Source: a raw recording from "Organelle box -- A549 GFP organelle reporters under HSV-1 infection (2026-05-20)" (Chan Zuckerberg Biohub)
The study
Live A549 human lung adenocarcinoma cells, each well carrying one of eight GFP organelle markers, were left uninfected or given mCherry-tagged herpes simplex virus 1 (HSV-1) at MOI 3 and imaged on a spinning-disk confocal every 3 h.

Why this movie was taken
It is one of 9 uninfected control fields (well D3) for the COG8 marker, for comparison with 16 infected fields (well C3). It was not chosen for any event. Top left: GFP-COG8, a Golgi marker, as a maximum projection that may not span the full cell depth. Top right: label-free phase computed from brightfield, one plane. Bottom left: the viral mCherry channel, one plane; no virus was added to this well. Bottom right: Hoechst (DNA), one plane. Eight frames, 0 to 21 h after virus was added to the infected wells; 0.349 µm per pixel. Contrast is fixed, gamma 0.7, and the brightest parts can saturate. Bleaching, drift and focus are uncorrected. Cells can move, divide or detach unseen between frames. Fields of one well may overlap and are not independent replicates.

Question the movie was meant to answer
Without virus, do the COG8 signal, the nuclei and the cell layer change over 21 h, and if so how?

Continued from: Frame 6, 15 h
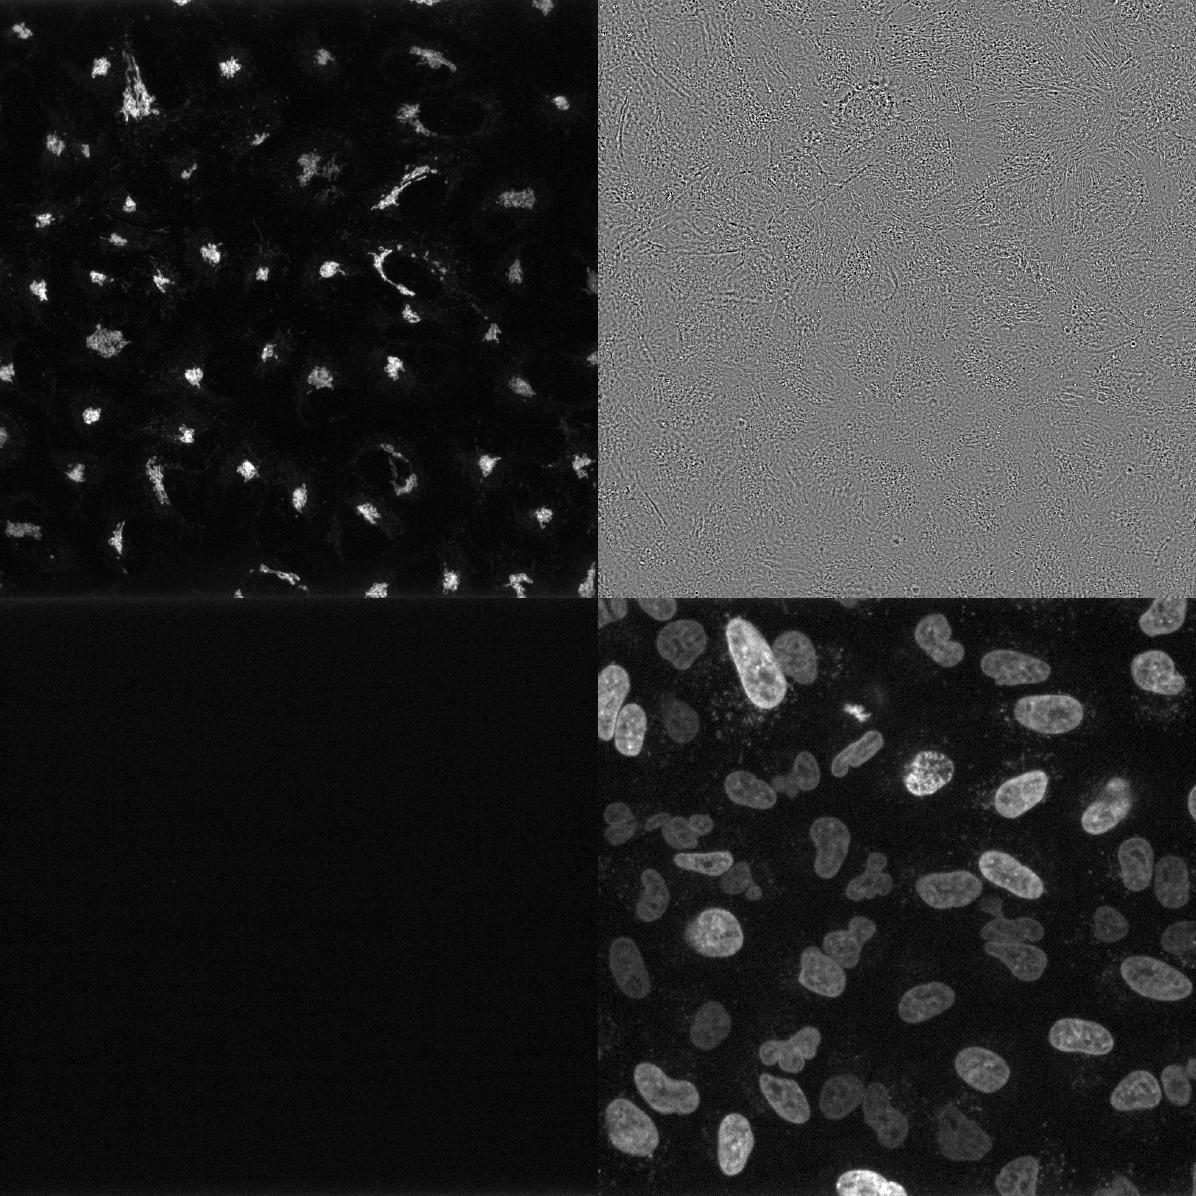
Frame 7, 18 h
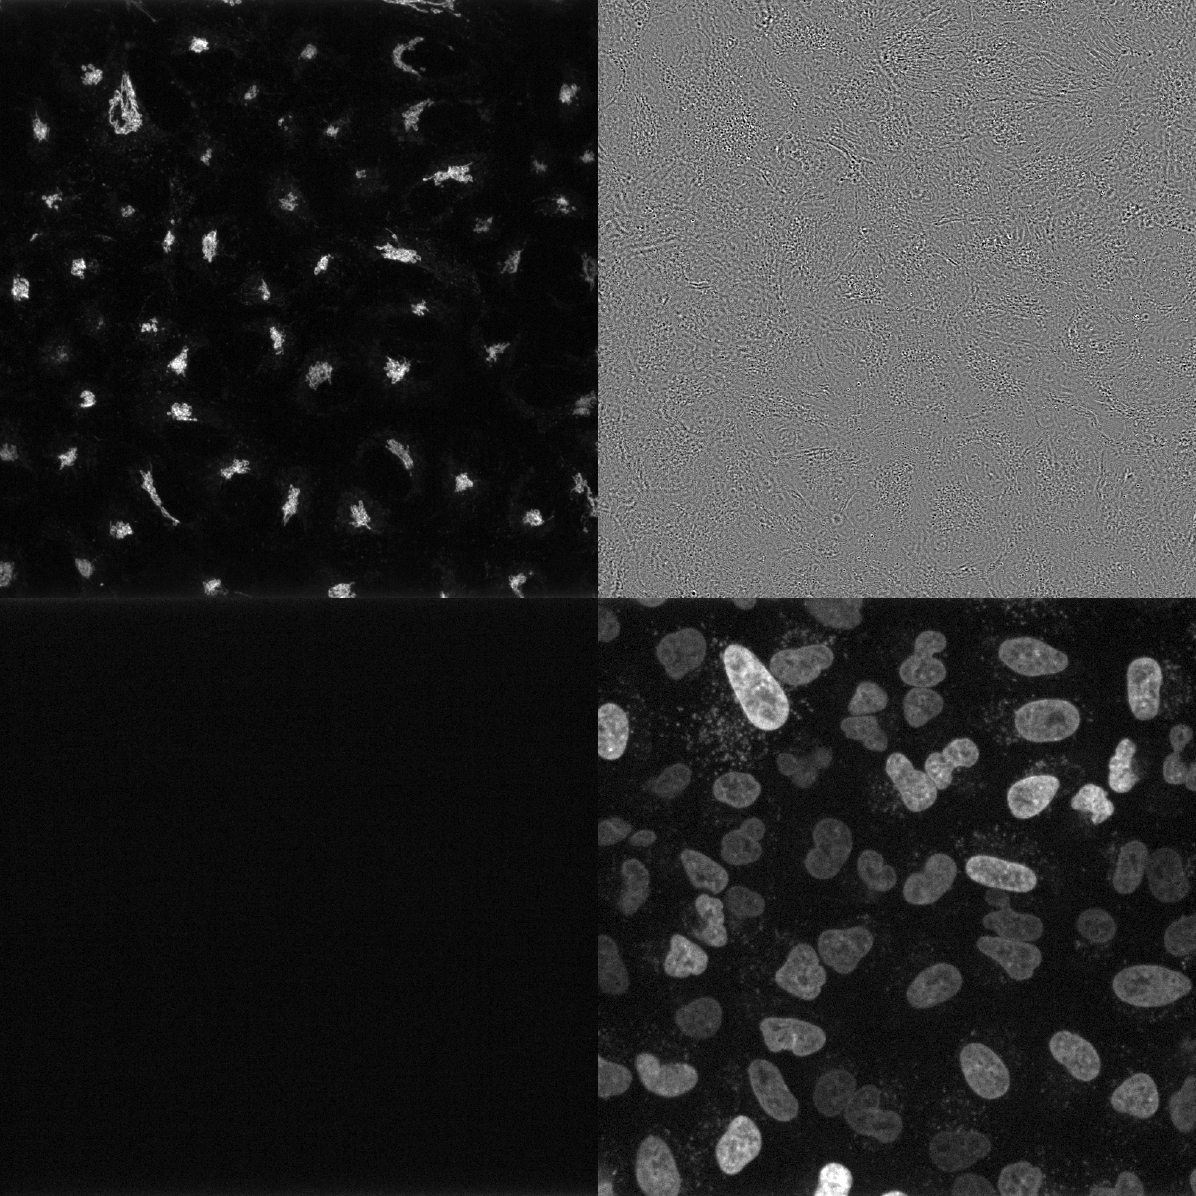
Without virus, Golgi loosening proves reversible and not a commitment to divide. Both cells with broken COG8 rings at 15 h keep a single, intact nucleus, yet COG8 has drawn back mainly to one side, probably by renewed microtubule- and dynein-based clustering. This weakens the 9 h suggestion that loosened ribbons forecast mitosis.

The mitotic cells of 15 h have left division. Two small nuclei lie where the metaphase plate was, and paired, lobed nuclei near the prophase site are probably daughters, with small COG8 clusters nearby. Two other cells, with broad COG8 patches and intact nuclei at 15 h, probably divided between frames. One pair of lobed daughters has a compact cluster each, while the other has only faint patches, so reassembly there is probably at an earlier stage.

No clear mitotic figure is visible now. Several older lobed nuclei have smoothed, favouring slow re-expansion in those cells, though others remain lobed. The viral channel stays dark.

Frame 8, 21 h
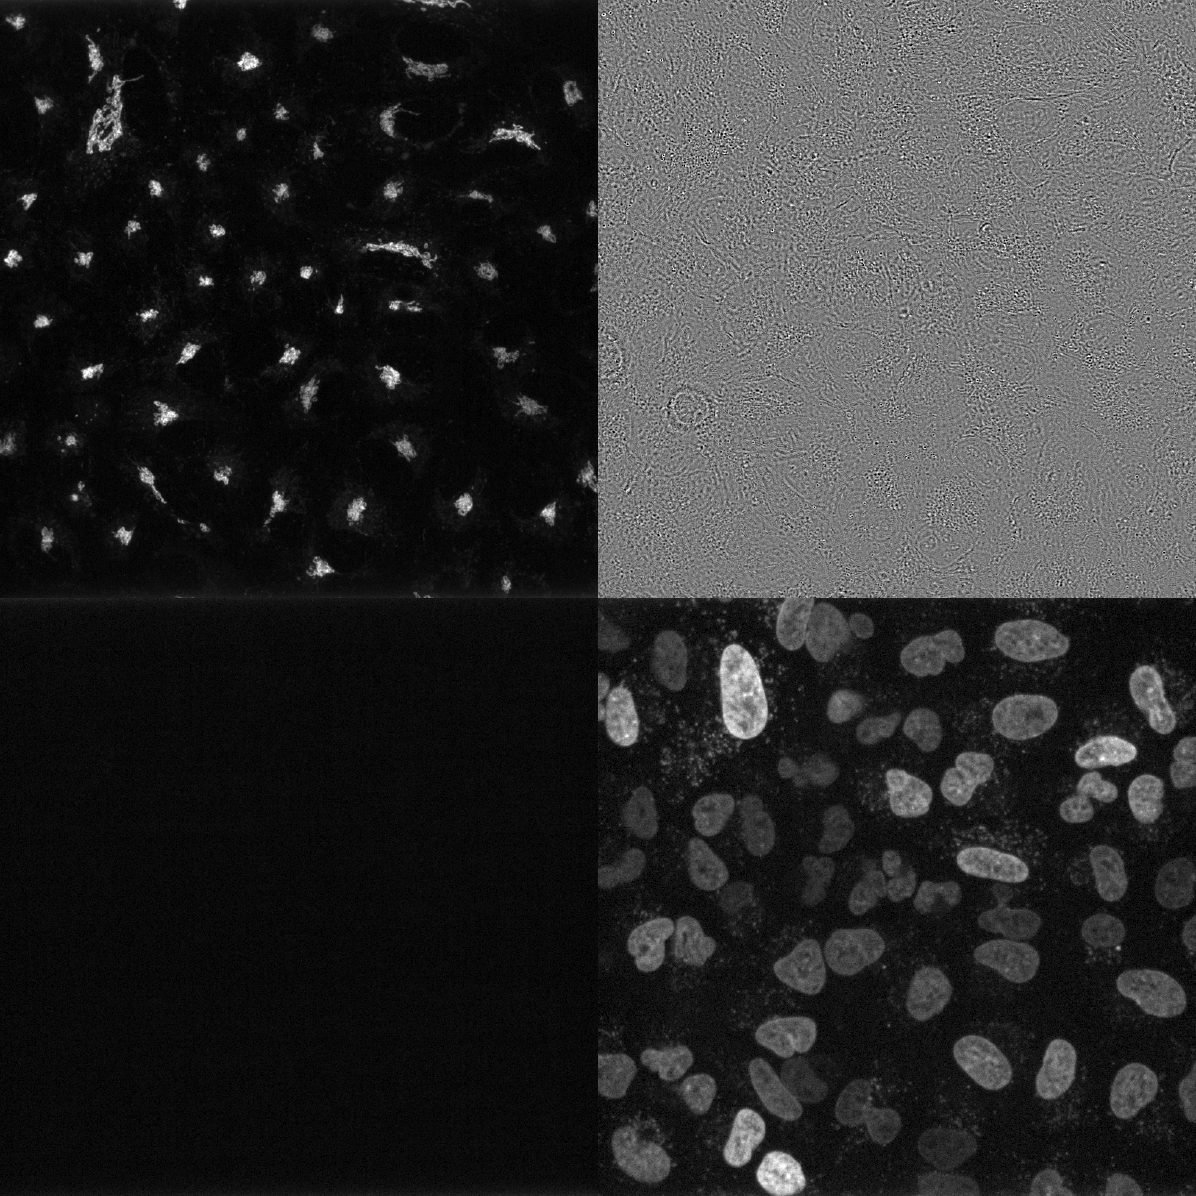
Division continues without virus, and most new daughters again hold gathered Golgi. Near the centre, three neighbouring nuclei at 18 h have given way to five smaller ones, several lobed, probably through two divisions; COG8 lies there in five compact clusters. At lower left, one notched nucleus has become two, with only small, weak COG8 patches nearby, so its Golgi is probably at an earlier stage of rebuilding.

At the left, two cells have rounded in phase where nuclei lay at 18 h, and neither shows a nucleus in the Hoechst plane. In the one fully in view, the compact COG8 cluster of 18 h has become a faint haze with a few specks, the pattern seen in mitotic cells here, so mitotic rounding with chromosomes lifted off the plane is likely. Death or detachment is possible, especially for the one cut by the edge.

Both former ring cells remain undivided, and neither has re-formed a ring: one stretches its COG8 along one long face of the nucleus, the other keeps a compact patch. Another undivided oval cell carries thin COG8 arms around its nucleus, as it did at 15 h, so an extended Golgi can last without division. Toward the right, one lobed daughter has nearly smoothed while its sister stays lobed, so recovery varies; the brighter smooth nucleus above them, with a large ribbon, is probably an undivided neighbour. The viral channel stays dark: over 21 h this control shows repeated Golgi cycling in a growing, increasingly crowded sheet.

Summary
These uninfected A549 cells keep the COG8-positive Golgi as a compact ribbon beside the nucleus, dismantle it for mitosis and rebuild one in each daughter. Mitotic kinases probably drive the dispersal, and microtubules and dynein the regathering; the movie does not label them. At 0 h one anaphase cell held only COG8 haze and specks; by 3 h its probable daughters each had a cluster. Mitotic cells with dispersed COG8 appeared again at 6, 9, 12 and 15 h, with daughters regaining clusters, sometimes weak at first. Cells with COG8 spread around the nucleus took different paths: some divided, but two ring cells at 15 h stayed undivided through 21 h. Cell-free space fell from about 10% of the field at 0 h to about 2% at 3 h and none of any size by 6 h. The sheet then grew crowded, with nuclei rising by eye from about 37 to 65, although migration may contribute. At 21 h two cells had rounded; one held only COG8 haze and specks, so it was probably in mitosis. The viral channel stayed dark.

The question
The movie answers it clearly for the layer and partly for Golgi and nuclei. The layer closes its gaps by 6 h and is crowded at 21 h. COG8 changes cyclically in single cells, but the population does not scatter it: separate COG8 clusters rise from about 34 to 59, roughly in step with nuclei. Their median area falls from about 43 to 25 µm² while total bright COG8 signal ends near where it began, so the Golgi is shared among more, smaller cells' worth of ribbon. Nuclei become more numerous and on average dimmer, and lobed ones become common from 9 h, but nuclear area per nucleus stays near 195 µm² at 0 and 21 h. Part of the dimming is not division: one nucleus that never divided lost about 30% of its mean Hoechst signal between 6 and 21 h at similar area. Three-hour gaps, single-plane Hoechst, saturation and uncorrected bleaching limit lineages and intensities. One field cannot show how infected cells differ.

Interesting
First, some daughter nuclei stay lobed for hours, and one keeps a rounded bud on a neck of Hoechst-positive chromatin from 12 to 21 h, already visible as a lobe at 9 h. It is a joined bud, not clearly a separate micronucleus. Lobing is not confined to late frames: a two-lobed nucleus at 0 h had become one smooth body by 6 h, and another uninfected field of this well shows lobed nuclei at 0 h, so light received during the movie cannot be the only cause. Slow re-expansion, missegregation or stress from Hoechst and light remain possible. The lobing is clear, its cause is not. Test with lamin B1 and centromere labels, plus cells imaged without Hoechst.

Second, a cell at the upper left keeps a large, bright nucleus undivided for 21 h, with a large, net-like COG8 Golgi beside it in later frames. At about 430 µm² it is nearly twice the area of a typical smooth nucleus. It may be polyploid or arrested, with Golgi size scaling to cell size. Persistence is fairly certain, the explanation a guess. Measure DNA content, EdU uptake and p21.

Third, the right-of-centre cell whose nucleus had smoothed by 6 h has COG8 along one side of it at 9 and 12 h, a broken ring at 15 h and mainly the opposite side at 18 and 21 h. Its Golgi may follow a moving centrosome, or the nucleus may rotate or shift. Identity is probable, mechanism uncertain. Image centrin, microtubules and a cell-cycle reporter every few minutes.

